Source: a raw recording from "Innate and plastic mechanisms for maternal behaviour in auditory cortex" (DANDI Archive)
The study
The authors image calcium in auditory cortex neurons of female mice during tones, recorded pup distress calls and calls morphed in tempo. They ask how much of the cortex's sensitivity to pup calls is innate, and how pup experience and oxytocin shape it.

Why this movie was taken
It is one of many recordings made to compare sound responses across animals and experience. This virgin female was co-housed with a mother and litter; during that time slowed calls were played while her oxytocin neurons were inhibited with halorhodopsin. Imaging was 24 h after her first pup retrieval. In vivo two-photon, one grey panel: synapsin-driven GCaMP6f in neurons, brighter as calcium rises with firing. Pup calls with changed intervals between syllables were played during the recording, but sound times are not stored; the session name contains '71b', listed as a prototypical call, and numbers that may code the morphs (unsure). The clip covers 59.14 s (232 frames, about 0.26 s apart) from raw frames 1008-1241 of 2020, so it starts mid-recording. Running mean of 3 frames (0.8 s), light smoothing, fixed contrast, gamma 0.7; no motion or bleaching correction. Scale unknown; orientation may be rotated or mirrored. The clip was not chosen for its content and may be uneventful.

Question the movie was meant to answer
Do neurons in this field change in brightness while morphed calls are played, and if so which ones, when and for how long?

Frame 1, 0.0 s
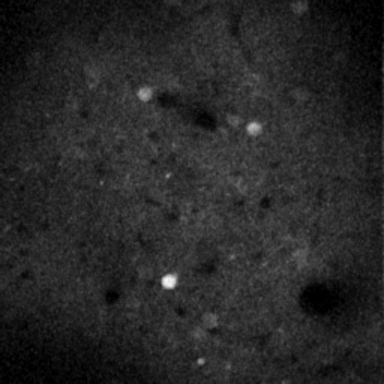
This is the auditory cortex of a living mouse, where neurons receive sound-driven input from the thalamus and from each other, and local inhibitory cells keep firing brief and sparse. When a neuron fires, calcium enters through voltage-gated channels and binds GCaMP6f, so its soma brightens within a fraction of a second and fades over roughly a second, which the 0.8 s averaging will blunt. The experiment asks which neurons respond to pup calls whose syllable timing has been altered. In other work, co-housing with pups broadened cortical tuning to call tempo, with oxytocin implicated; this female heard slowed calls while her oxytocin neurons were silenced.

At this moment the network looks mostly quiet. Three round somata stand out, two flanking a dark, elongated probable vessel and the brightest farther away, while a few others barely rise above the diffuse neuropil of labelled axons and dendrites. The bright cells look filled rather than ring-shaped, so they may carry much indicator, including in the nucleus, or have high resting calcium; one frame cannot show that they are firing. Small bright spots are probably processes or boutons, and the large dark oval is probably another vessel, which lacks indicator and shadows tissue below.

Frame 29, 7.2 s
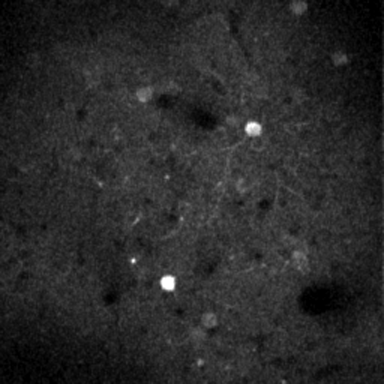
Two of the three prominent neurons fire in turn, several seconds apart. By 2.3 s the brightest cell has a strong calcium rise, probably from a burst of spikes, and its dendrites light up: a branching bundle on one side of the soma and shorter processes on the other. Spikes backpropagating into dendrites would open calcium channels there. Most of the arbor fades by 3.6 s while the soma stays bright through 7.2 s. Thin dendrites clear calcium quickly because they have much membrane for their volume; the soma is slower, perhaps with nuclear indicator, and may have fired again.

At 7.2 s the cell beside the vessel brightens, with fine branches running from it, while its partner across the vessel does not. Separate process segments and a small spot also appear, perhaps axons or dendrites of other cells. This could be a shared sound-driven input, but spontaneous firing or a slight focus shift could contribute.

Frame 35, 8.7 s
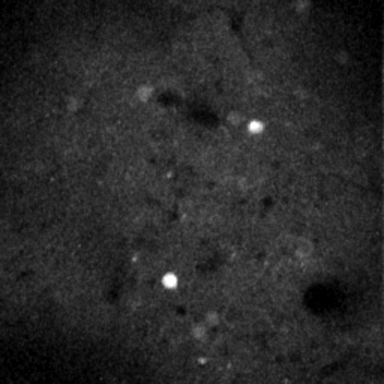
The vessel-side neuron continues its calcium rise. Its soma brightens until about 7.7 s, and a primary dendrite that forks near the soma stands out most at 7.4 to 7.7 s, consistent with a burst of spikes spreading back into the dendrites. The dendrites are nearly gone by 8.2 s, yet the soma is still bright at 8.7 s. Faster calcium clearance in thin branches could explain this, but the tissue also moves from about 7.9 s: two faint somata at the field's edge dim as others emerge, and the vessels shift. The imaging plane has probably changed depth, so some branches may have left focus rather than lost calcium.

The separate segment and small spot peak with the vessel-side dendrites at 7.4 to 7.7 s and fade over the next second, as brief calcium entry would, though the depth change may hasten their loss. Their matched timing keeps a shared input possible without showing one. The other bright neuron stays near display saturation, hiding further firing, and the partner across the vessel shows no clear response.

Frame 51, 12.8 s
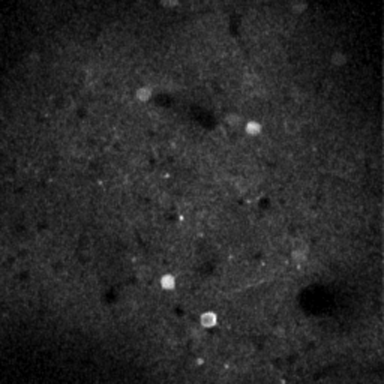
A third neuron fires between 12.0 and 12.8 s. It had been a dim soma near the brightest cell, and its calcium now rises abruptly in a ring around a darker centre. GCaMP6f is mostly kept out of its nucleus, so the ring is cytoplasm reporting a probable burst of spikes. Its equally dim neighbour does not join in, so this is not a shared local brightening. A thin process appears toward the large vessel at the same time, but no link to this soma is visible.

The two earlier cells recover over about 4 s, the brightest leaving saturation and the vessel-side cell rebounding slightly near 12.5 s, perhaps from a few spikes. This decay is slow for GCaMP6f. Indicator inside the nucleus, a large calcium load or continued firing could each explain it.

Elsewhere a small spot brightens at 10.0 s with a faint branching process, dims by 11.5 s and returns at 12.0 s, in views that stay fairly sharp, so it is probably a dendrite with two calcium rises. A short neurite beside a small vessel also lights briefly at 12.0 to 12.8 s. Several structures are therefore active near 12 s, but none can be tied to calls.

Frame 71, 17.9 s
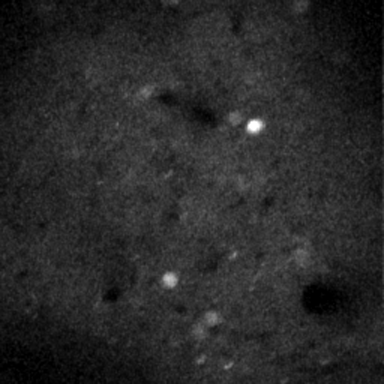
The vessel-side neuron fires again, about 9 s after its first event, probably in a stronger burst. Its soma is still modest at 15.4 s but saturates by 16.1 s, when calcium also fills long dendrites running out in several directions, more of the arbor than before. Backpropagating spikes probably carry the signal there, although a better-aligned focal plane could also reveal more branches. By 17.2 s only a proximal branch remains clear, while the soma is still saturated at 17.9 s, repeating the fast dendritic and slow somatic recovery. The dim cell beside it and its partner across the vessel do not join in.

Shortly before, at 14.8 to 15.1 s, a faint soma on the far side of the partner appears and is almost gone by 15.4 s. So brief a signal could be a few spikes or a momentary depth change.

The third neuron's ring loses most of its excess signal by 14.6 to 15.4 s, faster than the filled cells recovered, which fits slower clearance, or larger calcium loads, in those. Blurred somata and smeared spots at 17.9 s show tissue motion, so its further fading then is unreliable. One repeat cannot separate a call response from spontaneous bursting.

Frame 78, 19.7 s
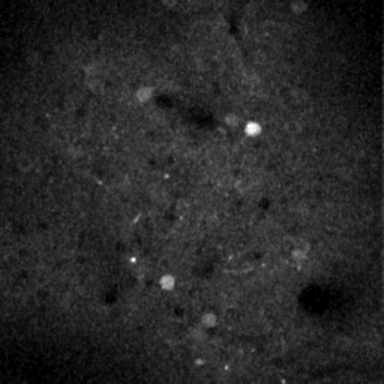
Small neurites become active again while no soma clearly starts a new burst. A compact spot near the originally brightest neuron is barely visible at 18.9 s, emerges at 19.2 s and is intensely bright by 19.5 to 19.7 s. A short segment near it and a thin, curved process on the side toward the large vessel also appear. The spot and segment are the pair that lit together near 7.5 s, so they are probably parts of one neuron, or cells sharing an input, filled with calcium by spikes in a soma outside the plane. The vessel-side neuron burst alongside them then but not now, which argues against their being its branches.

The tissue is also settling: smeared spots become points, cell outlines sharpen, and the third neuron's neighbour fades. Refocusing could therefore reveal the fainter processes, but the spot brightens far more than other points do, so real calcium entry is likelier there.

The vessel-side neuron only begins to leave saturation, about 3.5 s after its burst, again showing slow somatic clearance. Its partner across the vessel looks sharper rather than convincingly active.

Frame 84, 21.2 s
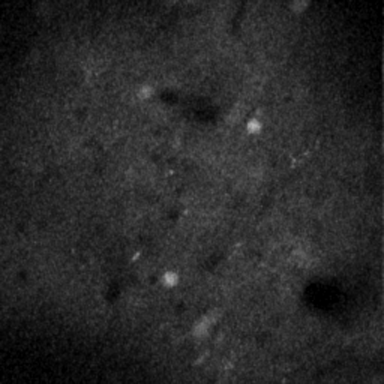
The active neurites clear their calcium while the somata stay quiet, and then the brain moves. Until 20.7 s the cells and vessels hold still, yet the intense spot near the originally brightest neuron falls to a modest point within about a second. The short segment and the curved process toward the large vessel also fade, mostly by 20.5 s. Fading in steady focus supports brief calcium entry over my alternative that refocusing revealed them. Their similar timing could mean one neuron's branches or several cells active together.

From 21.0 s the vessels shift, points stretch into streaks, and the third neuron and its neighbour merge into an elongated blur. The vessel-side neuron had dimmed only slightly, so its abrupt loss here is mainly displacement, probably from the animal moving, rather than faster calcium clearance. A beaded, branching neurite appears beyond that cell during the shift. It may be active, but a new focal plane could equally expose it.

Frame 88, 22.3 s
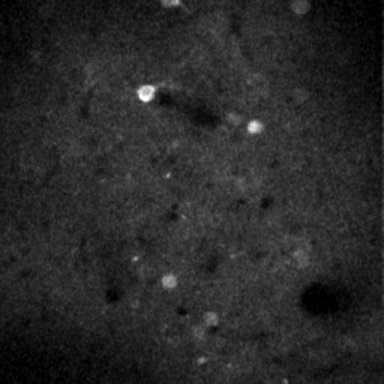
The partner across the vessel fires its first clear burst as the brain settles after the movement. Its soma is dim at 21.5 s, bright by 21.8 s and near saturation by 22.3 s. Refocusing alone is unlikely, because this cell stayed much dimmer in earlier sharp frames. Calcium lights a rim of cytoplasm around a less bright nucleus, so I was wrong to group this cell with the filled ones.

The vessel-side neuron regains its signal as focus returns, confirming that its sudden loss was displacement; it need not have fired again. The beaded neurite disappears over the same frames, so the shifted plane probably exposed it. The third neuron and its neighbour separate again without a clear burst.

Another bright soma with a short process enters at the field's edge by 22.0 s. It may be active too, but the shift could have carried it into view. The partner's burst could follow sound, movement or spontaneous input.

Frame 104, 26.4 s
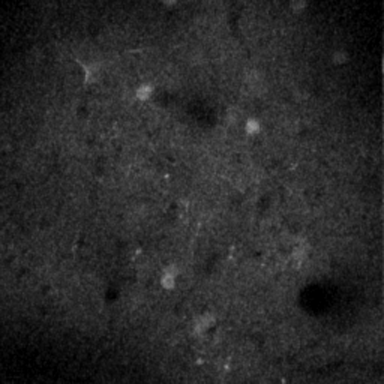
The partner across the vessel clears calcium from its burst, while a neuron beyond it appears. The partner's rim is near saturation at 22.3 s but drops sharply by 23.0 s, then fades more slowly through 25.6 s. Pumps and exchangers probably remove the calcium once spiking stops. The vessel-side neuron declines less steeply and with small fluctuations, consistent with its slower, filled soma. The bright cell at the field's edge also dims, which makes a real transient there likelier than I first allowed, though drift could contribute.

Beyond the partner, an angular cell body with Y-shaped processes and a longer branch emerges at 23.0 s in a fairly sharp view, probably a neuron grazed by the imaging plane that fires weakly. It weakens by 24.3 to 25.1 s and returns sharply at 26.4 s. It could have a second calcium rise, but at 26.4 s the vessel edges soften, the third neuron and its neighbour merge, and other fine processes emerge. A depth shift therefore explains that return at least as well, and makes the somata's final dimming unreliable as a measure of calcium clearance.

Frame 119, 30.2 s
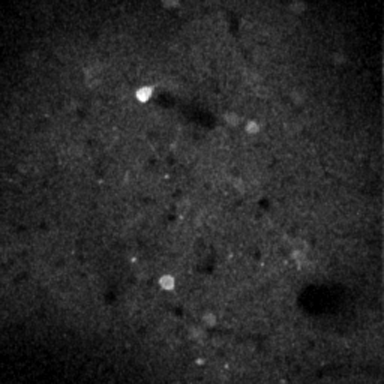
The partner across the vessel fires again, about 5 s after its first burst, and this time its calcium stays high. The rise begins near 26.6 s, during the largest brain displacement so far, but it outlasts that movement. Its cytoplasmic rim is strongly bright by 27.1 s, most of all where a short process leaves the soma. By 28.2 s the darker centre has filled in, either because calcium reached nuclear indicator or because a depth shift or display saturation hid the ring. It stays bright through 30.2 s, whereas the first burst lost half its rise in about 1.3 s, so spiking was probably prolonged or repeated. The brief dip at 29.7 s comes with blur and recovers.

The originally brightest neuron then fires between 29.7 and 30.2 s, its first clear burst since the opening seconds. It was dimmer in the sharper view at 28.9 s, so refocusing alone is unlikely. Its ring-like rise suggests I overstated how filled it is.

The angular cell beyond the partner stays visible to about 28.2 s and fades by 28.9 s as focus changes, so its activity remains uncertain. The vessel-side neuron and third neuron stay quiet, leaving firing staggered.

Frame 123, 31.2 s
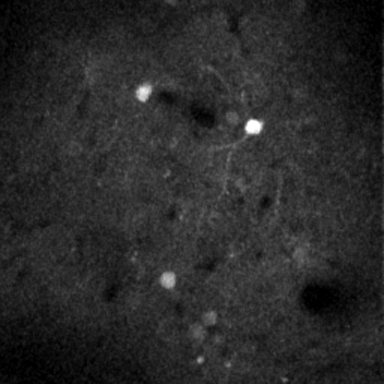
The vessel-side neuron fires its third burst, about 15 s after its second. Its soma is still modest at 30.5 s, strongly bright by 30.7 s and saturated by 31.0 s, while the dim cell next to it stays unchanged. Calcium also lights the forked dendrite on the side away from the vessel, probably through backpropagating spikes opening calcium channels. More branches appear by 31.2 s, including a curved process on the opposite side and a separate distal segment. Spikes invade dendrites in milliseconds, so this gradual spread reflects averaging and a slight depth change, not conduction speed.

That depth change is evident from about 31.0 s, when the originally brightest neuron loses its ring and small spots fade or smear. Its dimming and the partner's partial dimming are therefore uncertain as calcium clearance. The vessel-side burst began within about a second of the originally brightest neuron's, the closest pairing so far among the prominent cells, which could mean shared input or chance.

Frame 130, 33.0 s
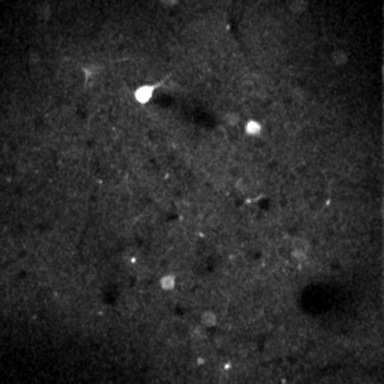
The partner across the vessel fires its third and strongest burst, starting about a second after the vessel-side neuron's. Its soma brightens at 31.5 s, saturates by 31.7 s and stays there through 33.0 s, while calcium fills a tapering main dendrite and a finer branch. Backpropagating spikes probably carry the signal there; the dendrites weaken by 32.8 s while the soma holds, as in the other cells. Three neurons have now fired in sequence within about 2 s, which makes shared input, such as sound or arousal, more plausible, though call times are unknown.

The vessel-side neuron's dendrites fade by 32.3 s, partly through calcium clearance. Its soma dims then as outlines soften and brightens again by 33.0 s as they sharpen, so a new burst is not needed.

The spot near the originally brightest neuron lights from 32.3 s, and by 33.0 s a short neurite by a small vessel, the one that lit briefly near 12.5 s, and the angular neuron beyond the partner brighten too. Refocusing may help reveal them, but they were dark or much dimmer in earlier views at least as sharp, so calcium entry is likelier.

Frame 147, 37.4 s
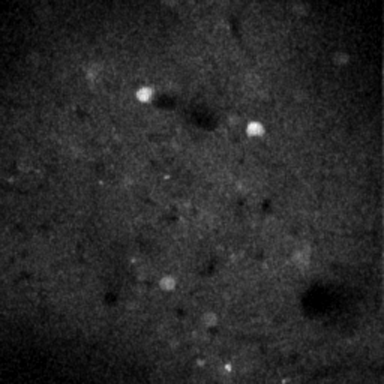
The angular neuron beyond the partner fires while the partner recovers from its strongest burst. The angular soma peaks at about 33.5 s and is dim again by 35 s, with a curved branch toward the partner and a thin, long neurite passing beside the partner. Focus is steady through most of this, which favours calcium entry; the long neurite may be its own or another active cell's.

In the partner, calcium leaves the dendrites well before the soma. The tapering main dendrite is mostly gone by 34.6 s, while the soma stays saturated to about 35.8 s and shows internal texture again only by 37.4 s, more than 5 s after the burst began. Its first burst lost half its rise in about 1.3 s, so prolonged spiking or a larger calcium load is likely here.

The vessel-side neuron declines until 35.8 s, then rises by about 40% by 36.6 s and starts a slow decline. Outlines were sharp before the rise and neighbouring cells do not brighten with it, so a weaker burst without visible dendrites is likelier than refocusing.

A short neurite between that cell and the large vessel is bright at 35.3 s and nearly gone by 36.6 s, probably through brief calcium entry. The third neuron stays quiet.

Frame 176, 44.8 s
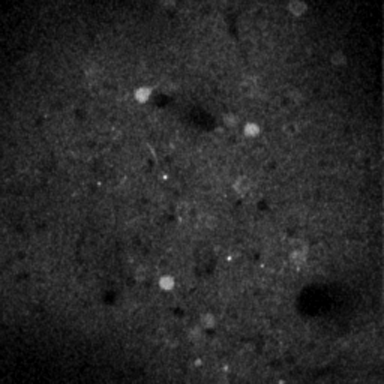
The partner across the vessel fires its fourth clear burst by 39.9 s, about 8 s after its third, and the previously silent dim cell beside the vessel-side neuron joins it. The partner's soma saturates and calcium lights a dendrite leaving it; the soma then recovers over about 5 s. The dim cell loses half its rise by 41.0 s. Fine points are smeared in both frames, so refocusing alone explains its brief rise poorly. The vessel-side neuron does not brighten with them, so any shared input was selective, and two cells coinciding could still be chance.

The originally brightest neuron follows separately: its cytoplasmic rim is bright by 42.2 s and peaks near 42.7 s, with faint dendrites, and its centre peaks about a quarter of a second later. The rim then falls faster, so by 43.5 s the soma looks filled although both parts are dimming, and by 44.8 s about half the rise is gone. Slower clearance of calcium seen by indicator in the nucleus could explain this, though light from above and below the plane contributes.

At 44.8 s a curved neurite and a spot near it stand out, while a ring-shaped soma appears at the edge. The neurite was faintly visible at 38.7 s, so activity or sharper focus could explain it.

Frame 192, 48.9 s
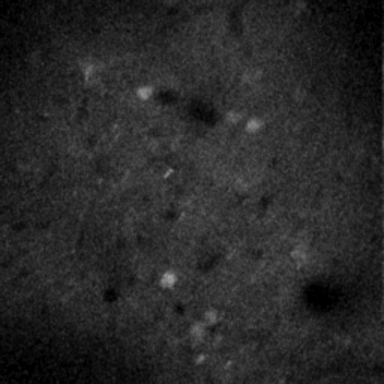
The angular neuron beyond the partner fires again, more than 14 s after its last event, while the three prominent somata start no clear new bursts. Its soma is barely visible at 46.9 s, appears with processes by 47.6 s and is brighter at 48.1 s, when a curved branch extends toward the partner. The long, thin neurite beside the partner lights up with it, as it did near 33.5 s. It may belong to the angular cell, with backpropagating spikes raising its calcium, but no continuous link is visible, so a second active neuron sharing its input is possible.

Neither the angular soma nor the long neurite stood out at 44.8 s, although fine points were just as sharp, which favours calcium entry over refocusing. The short curved neurite and nearby spot were already bright then; they fade and return together as focus softens and sharpens, so their activity is less certain.

By 48.9 s the vessels shift and points streak, so the loss of processes and the dimming of all somata cannot be read as calcium clearance.

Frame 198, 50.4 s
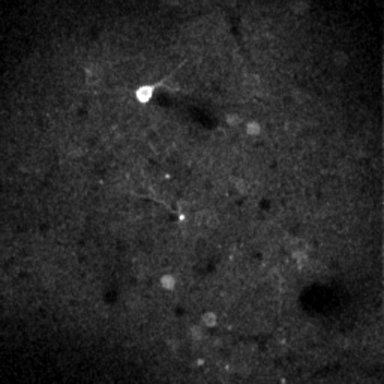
The partner across the vessel fires its fifth clear burst, about 10 s after its fourth, as the brain settles from the movement. Its soma is unremarkable until 49.7 s. Calcium lifts the cytoplasmic rim at 49.9 s, brings it near saturation around a darker nucleus by 50.2 s and partly fills the centre by 50.4 s, while a forked dendrite lights up, probably through backpropagating spikes.

Nearly in step, a neurite by a small vessel gains a branching arm and an intense spot. Streaked points are sharpening too, but another spot nearby only becomes compact, so real calcium entry is likelier here. The same spot and branch lit near 10 s, when the partner was quiet, so they probably belong to another neuron that fires with the partner this time, by shared input or by chance.

The vessel-side, originally brightest and third neurons sharpen without bursting. The angular soma stays faint as focus returns, supporting a transient that has since cleared. The partner's first burst also followed movement, so arousal or movement is a possible trigger, as is sound.

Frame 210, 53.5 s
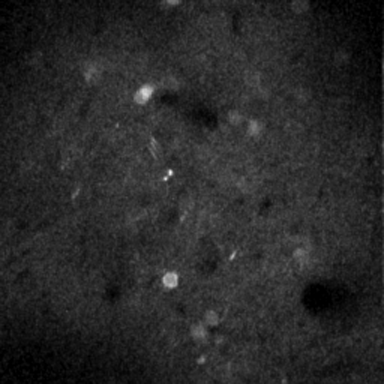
The angular neuron beyond the partner fires again, about 4 s after its last event. Its soma emerges by 51.5 s and is bright at 52.0 to 52.5 s, and a curved branch extends toward the partner by 52.5 to 53.0 s. The long neurite passing the partner reappears at 52.0 s, so both have now lit together near 33.5, 48 and 52 s. This strengthens a link, by a shared cell or shared input, although a recurring depth change could reveal both.

The soma at the field's edge that brightened near 22 s also fires, with its short process clear by 51.5 to 52.0 s in a steady view. The partner clears calcium from its fifth burst. Its forked dendrite fades first, and its soma leaves saturation around 52.5 s. The intense spot and branching arm by the small vessel fade sooner, while a short segment and spot between these regions brighten through 53.0 s in fairly steady focus, favouring calcium entry.

At 53.5 s movement doubles the spot and triples the segment through frame averaging, so the partner's final drop is unreliable. The originally brightest neuron nevertheless brightens around its rim, perhaps starting a burst, though a depth shift could contribute.

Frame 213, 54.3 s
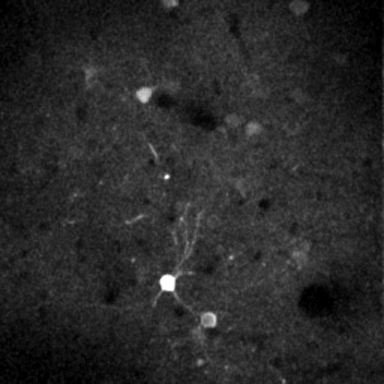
The originally brightest neuron fires a strong burst, which confirms that its rim brightening at 53.5 s was the onset. Its cytoplasmic ring intensifies by 53.8 s and the whole soma saturates by 54.0 s, while calcium fills a branching bundle on one side and shorter processes on the other, the same layout as in its opening event. Backpropagating spikes probably open calcium channels along these dendrites. Their gradual sharpening through 54.3 s also reflects frame averaging and the settling brain, as the doubled spot merges into one.

The third neuron joins within about half a second, its first clear burst since 12 s. Its ring brightens well above its level in earlier sharp views, while its neighbour stays dim, so refocusing alone is unlikely. A process from the bursting cell reaches toward it, but that does not show a synapse; shared input is equally possible.

The vessel-side neuron and its partner start no clear burst. Another burst has followed movement, so arousal remains as plausible a trigger as sound.

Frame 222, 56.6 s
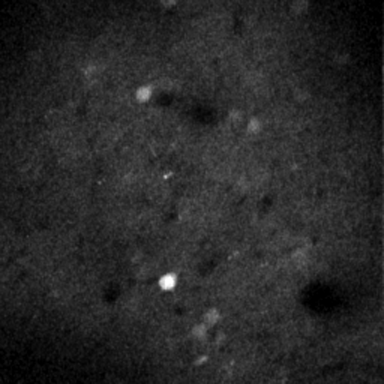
The originally brightest neuron clears calcium from its dendrites while its soma stays loaded. The branching bundle is faint by 54.8 s and nearly gone by 55.0 s, and the shorter processes shrink back toward the soma. Focus softens slightly then, but the branches stay absent when the spots are sharp again at 55.8 s, so calcium clearance is the better explanation. The soma remains saturated through 56.3 s, which could hide any further spikes.

The third neuron's ring fades steadily and is clearly dimmer in the sharp view at 55.8 s, consistent with a brief burst and cytoplasmic calcium removal.

A short neurite between the vessel-side neuron and the large vessel brightens at 54.8 to 55.0 s and is faint by 55.8 s. It is probably the one active near 35 s, and its fading as nearby points sharpen favours brief calcium entry. Neither cell flanking the vessel starts a burst.

By 56.6 s movement doubles the spot and blurs the third neuron toward its neighbour, so final dimming is unreliable.

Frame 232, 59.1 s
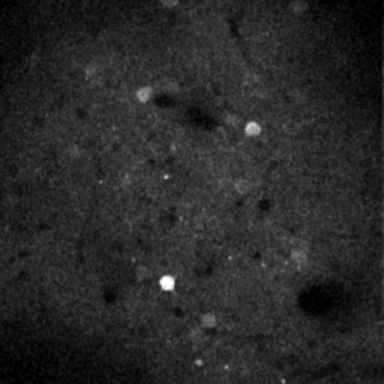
The vessel-side neuron fires again, in its fourth strong burst, about 27 s after its third and 21 s after the weaker rise near 36.5 s. Its soma is still modest at 57.3 s although the view has sharpened, brighter by 57.9 s and strongly bright from 58.4 s to the end, so refocusing alone is unlikely. Faint fine processes near it at 58.4 s may be its dendrites.

Just before, a ring-shaped soma near the angular neuron, seen only faintly and briefly near 15 s, appears with a short process at 57.1 to 57.6 s and fades by 57.9 s in a comparably sharp view, which suggests brief firing. A curved neurite is visible only at 58.4 to 58.6 s. The plane shifts then, but resembles that at 56.6 s, when the neurite was absent, so calcium entry is somewhat likelier.

The originally brightest neuron stays saturated 5 s after its burst, while the partner and third neuron show no new one.

Over the minute, a few neurons burst repeatedly and mostly out of step, with recoveries lasting from about a second to ten or more. Without sound times, neither call responses nor effects of pup experience can be assigned.

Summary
Auditory cortex neurons integrate thalamic and local input. Spikes admit calcium, which binds GCaMP6f, and pumps and exchangers then remove it. Most labelled cells here stayed dim, while three neurons carried most of the visible activity. The originally brightest neuron had a strong rise by 2.3 s, then burst near 30, 42 and 53.5-54 s. The vessel-side neuron burst near 7, 16, 31 and 58 s, with a weaker rise near 36.5 s. Its partner was quiet until 21.8 s, then burst five times, near 22, 27, 31.7, 40 and 50 s. The third neuron burst at 12 and 54 s and the dim cell beside the vessel-side neuron at 40 s. The angular neuron probably fired near 33.5, 48 and 52 s, and perhaps near 23 and 27 s. A soma at the field's edge brightened near 22 and 51.5 s.

During strong bursts calcium also filled dendrites, probably through backpropagating spikes. Dendrites usually cleared in about a second, while somata often stayed loaded for several. Some neurites lit repeatedly at the same place, such as the spot and branching arm by a small vessel near 10 and 50 s, so they probably belong to neurons whose somata lie outside the plane. Firing was mostly staggered, apart from a three-cell sequence between 29.7 and 31.7 s. Brain movement repeatedly shifted the plane, so some dimming and reappearing processes are not calcium changes.

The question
The movie answers this partly. Neurons do change brightness during the recording, and the clearest are the originally brightest neuron, the vessel-side neuron and its partner. Recovery ranges widely: the dim cell and the partner's first burst lose half their rise in about 1.3 s or less, while strong bursts in the three prominent cells stay elevated for several seconds, and the originally brightest neuron's opening burst is not half-recovered until about 14.6 s. Averaging and saturation limit the timing. Among the frames shown, 19.7 and 31.2 s show the vessel-side neuron loaded, the latter with dendrites; 59.1 s shows it bright again beside the saturated originally brightest neuron. At 48.9 s movement makes changes unreliable. The movie does not show that calls caused any burst, because sound times are missing. In a tone recording from the same mouse, whose vessels and somata match this field, the originally brightest neuron, the partner and the third neuron also burst repeatedly, so such bursting is not confined to pup calls. The movie therefore cannot reveal tempo preference, or effects of co-housing or oxytocin silencing.

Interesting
1. Bursts sometimes followed or accompanied movement: the partner near 22, 27 and 50 s, and the originally brightest neuron at 53.5-54 s. Running raises ongoing activity in many auditory cortex neurons, though on average it weakens sound responses [PMC10499203]. The link here is weak: 8 of 16 burst onsets fell during or within 2 s after a displacement, against about 6 expected by chance. Confidence is low, and focus changes too. Test with motion-corrected traces, pupil and running measurements, and silent trials.

2. Somata stayed loaded long after dendrites cleared, and in the originally brightest neuron at 42.7-43 s the centre peaked slightly after the cytoplasmic rim and fell more slowly. Calcium may be seen by indicator in the nucleus, or spiking may continue. Nuclear filling would also matter because cortical neurons with nucleus-filled GCaMP can respond abnormally [PMC9699699]. The slow soma is fairly certain; the cause is not. Test with nuclear-excluded GCaMP, a nuclear marker and cell-attached recording.

3. The partner became active only after 21 s, then burst repeatedly, losing half its rise in little more than a second at first but staying saturated for about 4 s after its strongest burst. This could reflect changing stimuli, network state or spike number. The variation is fairly certain; its cause is unknown. Test with repeated, time-stamped calls and interleaved silence.

